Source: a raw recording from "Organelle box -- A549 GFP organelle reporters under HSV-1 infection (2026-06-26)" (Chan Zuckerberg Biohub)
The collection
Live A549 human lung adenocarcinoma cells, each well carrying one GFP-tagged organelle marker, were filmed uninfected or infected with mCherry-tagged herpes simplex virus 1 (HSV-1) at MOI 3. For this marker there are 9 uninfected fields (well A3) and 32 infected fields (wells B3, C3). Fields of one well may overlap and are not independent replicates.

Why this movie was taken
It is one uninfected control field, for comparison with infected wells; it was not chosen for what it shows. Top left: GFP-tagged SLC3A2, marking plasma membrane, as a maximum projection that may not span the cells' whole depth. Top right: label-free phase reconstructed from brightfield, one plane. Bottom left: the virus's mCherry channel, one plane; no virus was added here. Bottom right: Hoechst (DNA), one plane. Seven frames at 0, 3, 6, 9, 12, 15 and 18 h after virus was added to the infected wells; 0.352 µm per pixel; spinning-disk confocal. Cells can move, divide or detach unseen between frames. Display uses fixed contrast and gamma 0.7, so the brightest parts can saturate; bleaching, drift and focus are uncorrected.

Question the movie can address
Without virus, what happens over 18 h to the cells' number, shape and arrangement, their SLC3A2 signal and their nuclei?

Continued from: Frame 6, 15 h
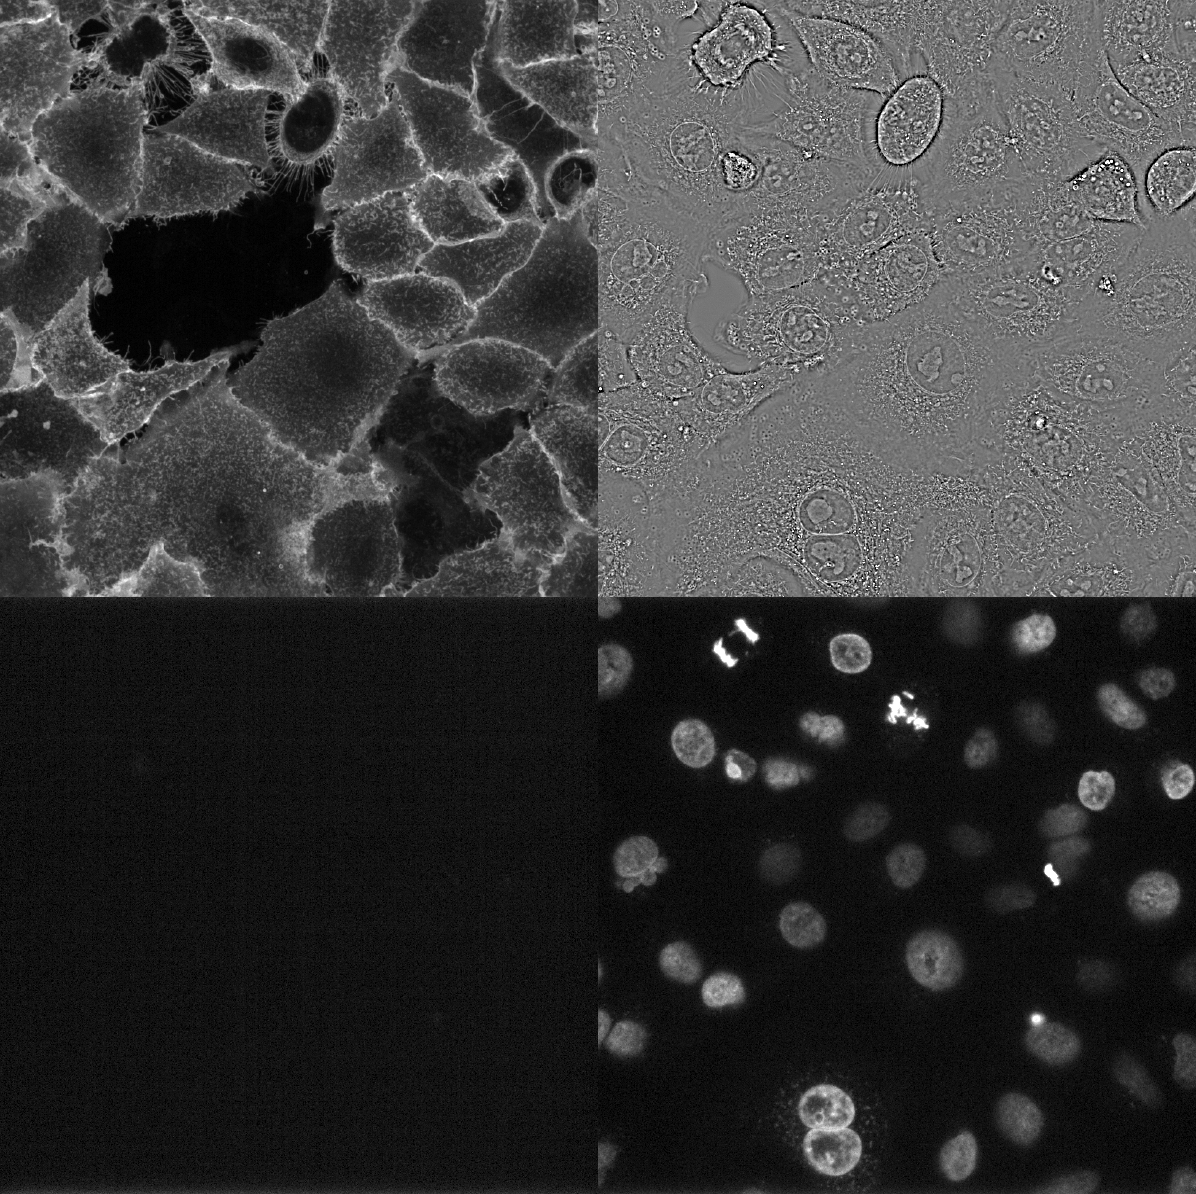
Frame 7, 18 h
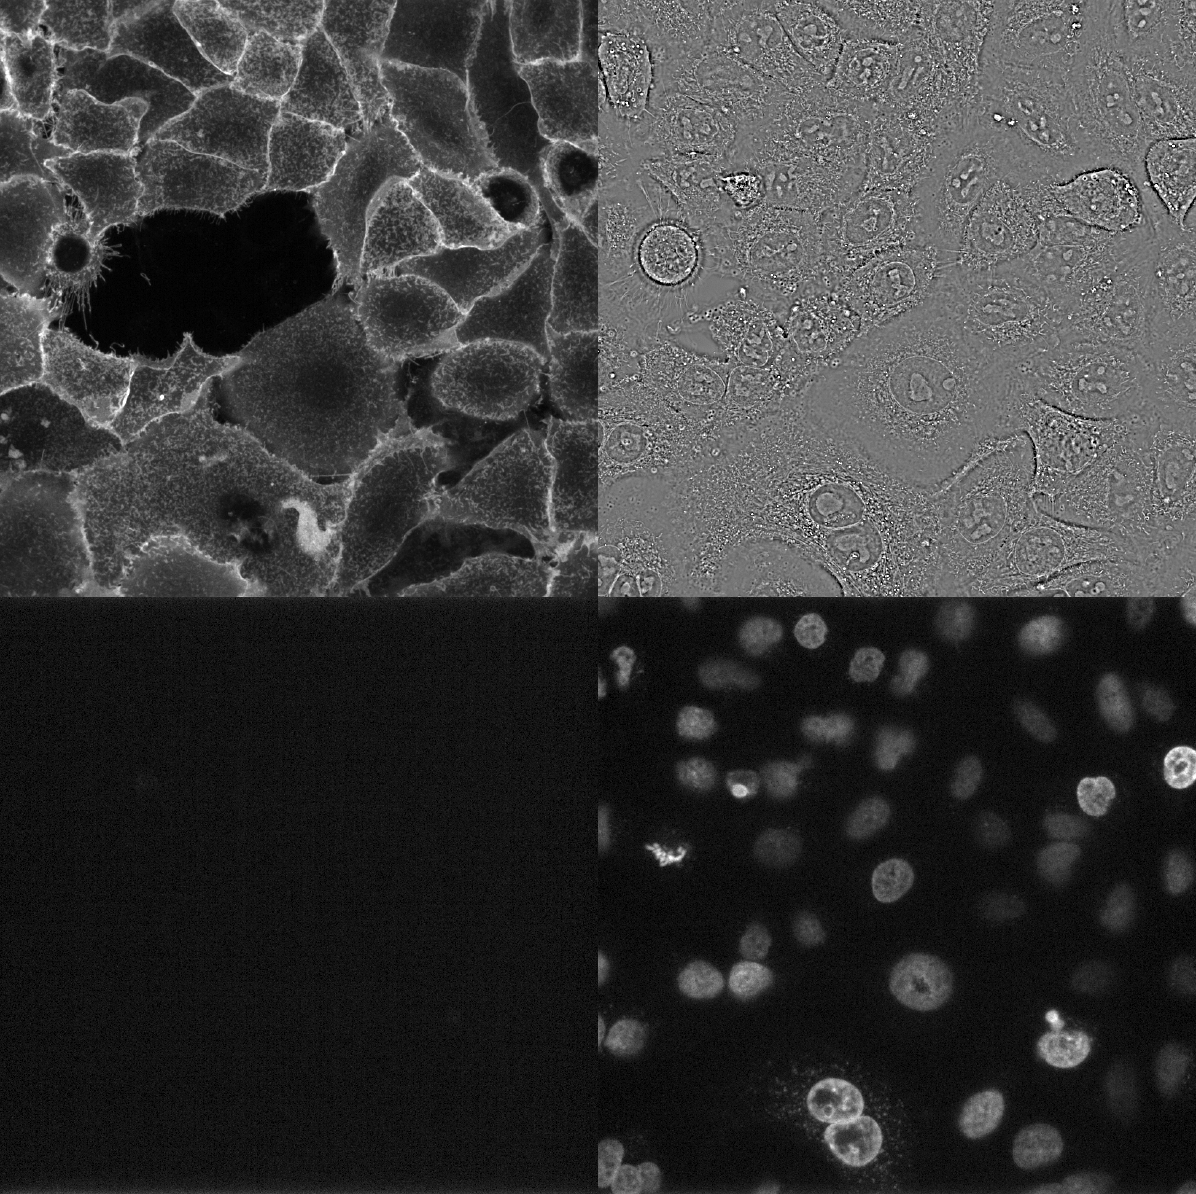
Division continues to the end, taking the field to about fifty-five nuclei from about thirty-five. Both cells in mitosis at 15 h have been replaced by flatter neighbours, so they probably divided successfully. At the gap's rim, a newly rounded cell has condensed chromosomes and radial SLC3A2-rich retraction fibres. It is probably the cell with the suspected micronuclei, suggesting that this abnormality did not prevent mitotic entry. Two other phase-dense cells stay rounded over intact interphase nuclei, so rounding alone does not mean mitosis.

Beside the remaining opening, one nucleus has given way to two smaller ones in compact, SLC3A2-dim cells, probably another division preserving low expression. That opening has shrunk, although the unlabelled region remains large. The weakly labelled cell beside the compact DNA body has contracted as neighbours crowd in, and its nucleus has brightened about twofold in Hoechst while many others dimmed; it may have risen into focus, or be condensing chromatin.

The binucleate cell has kept both nuclei throughout. Its patchy dark zone has grown since 15 h, so it may have thickened locally; a new bright SLC3A2 patch beside it may be folded membrane or leftover overlap from the departing neighbour.

Without virus, this field therefore grows more crowded, retaining surface SLC3A2 without a clear fall in brightness, and mostly intact nuclei. The exceptions are sparse compact DNA and another multilobed nucleus at the field's edge. There is no clear mCherry signal.

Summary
A549 cells spread, probably by actin-driven protrusion, hold neighbours through remodelling contacts, and round up to divide while retraction fibres keep them tethered. SLC3A2 stays at their surfaces, especially along cell-cell borders.

At 0 h, about thirty-five nuclei lay in loose islands. By 3 h, cells had moved and exchanged contacts, and by 6 h, a branched binucleate cell had become a broad disc. A weakly labelled cell divided between 3 and 6 h, and its daughters had respread by 9 h. Divisions became more frequent by 12 h. At 15 h, one cell was in late anaphase and another probably in prometaphase, and both had probably divided by 18 h. The anaphase cell had carried paired nuclear bodies from 0 to 12 h.

A cell whose nucleus bulged at 9 h and was clearly lobed at 12 and 15 h was probably the one in mitosis at 18 h. By then, about fifty-five nuclei occupied the field and the substrate was nearly covered. One shrunken cell persisted throughout, without clear spread of death.

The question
Without virus, nuclei increase from about thirty-five to about fifty-five, counting those cut by the edge, through visible divisions and perhaps some migration into the field. Cells pass from elongated or branched forms in loose islands (0 h) to a crowded, mostly flattened sheet (18 h). SLC3A2 stays at the surface without a clear fall in brightness and outlines more borders, while its uneven expression persists. Most nuclei stay smooth and intact, apart from mitotic figures, a few paired or lobed nuclei, and sparse compact DNA present from the start.

The movie answers number, shape and arrangement clearly, but SLC3A2 and nuclei only partly. Incomplete depth, focus and bleaching prevent reading brightness as protein or DNA amount, and three-hour gaps hide many divisions. A second uninfected field of this well also filled in and held mitotic cells at 18 h, but fields of one well are not independent replicates.

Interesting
1. Cells with almost no SLC3A2 signal divided and stayed dim, so the large dark region at 18 h is mostly covered by cells. They probably lack or silence the tag. The persistence is clear, but the cause is not. Antibody staining for total SLC3A2 and sorting with regrowth would separate tag loss from protein loss.

2. A compact DNA body stayed beside a weakly labelled cell's nucleus from 0 to 18 h as both shifted, and from 3 to 15 h a 4–5 µm ring of SLC3A2-positive membrane moved with it. It may be an engulfed apoptotic fragment, since airway epithelial cells can ingest apoptotic cells (PMC7448217), though adhesion on top, or the fragment's own membrane, would look similar. I am fairly confident they travel together. Confocal stacks with a lysosomal marker would test uptake.

3. Two cells with paired nuclei differed. One, of ordinary Hoechst brightness, reached anaphase. The large one kept two intensely stained nuclei, with cytoplasmic puncta, and was not seen dividing. It may be polyploid, but 18 h is too short to call it arrested, and weak Hoechst efflux could also brighten it, since a side population of A549 cells expresses the exporter ABCG2 (PMC6000669). Confidence is low. FUCCI, fixed-cell DNA measurement and an ABCG2 inhibitor would help; mitochondrial and mycoplasma tests would address the puncta.

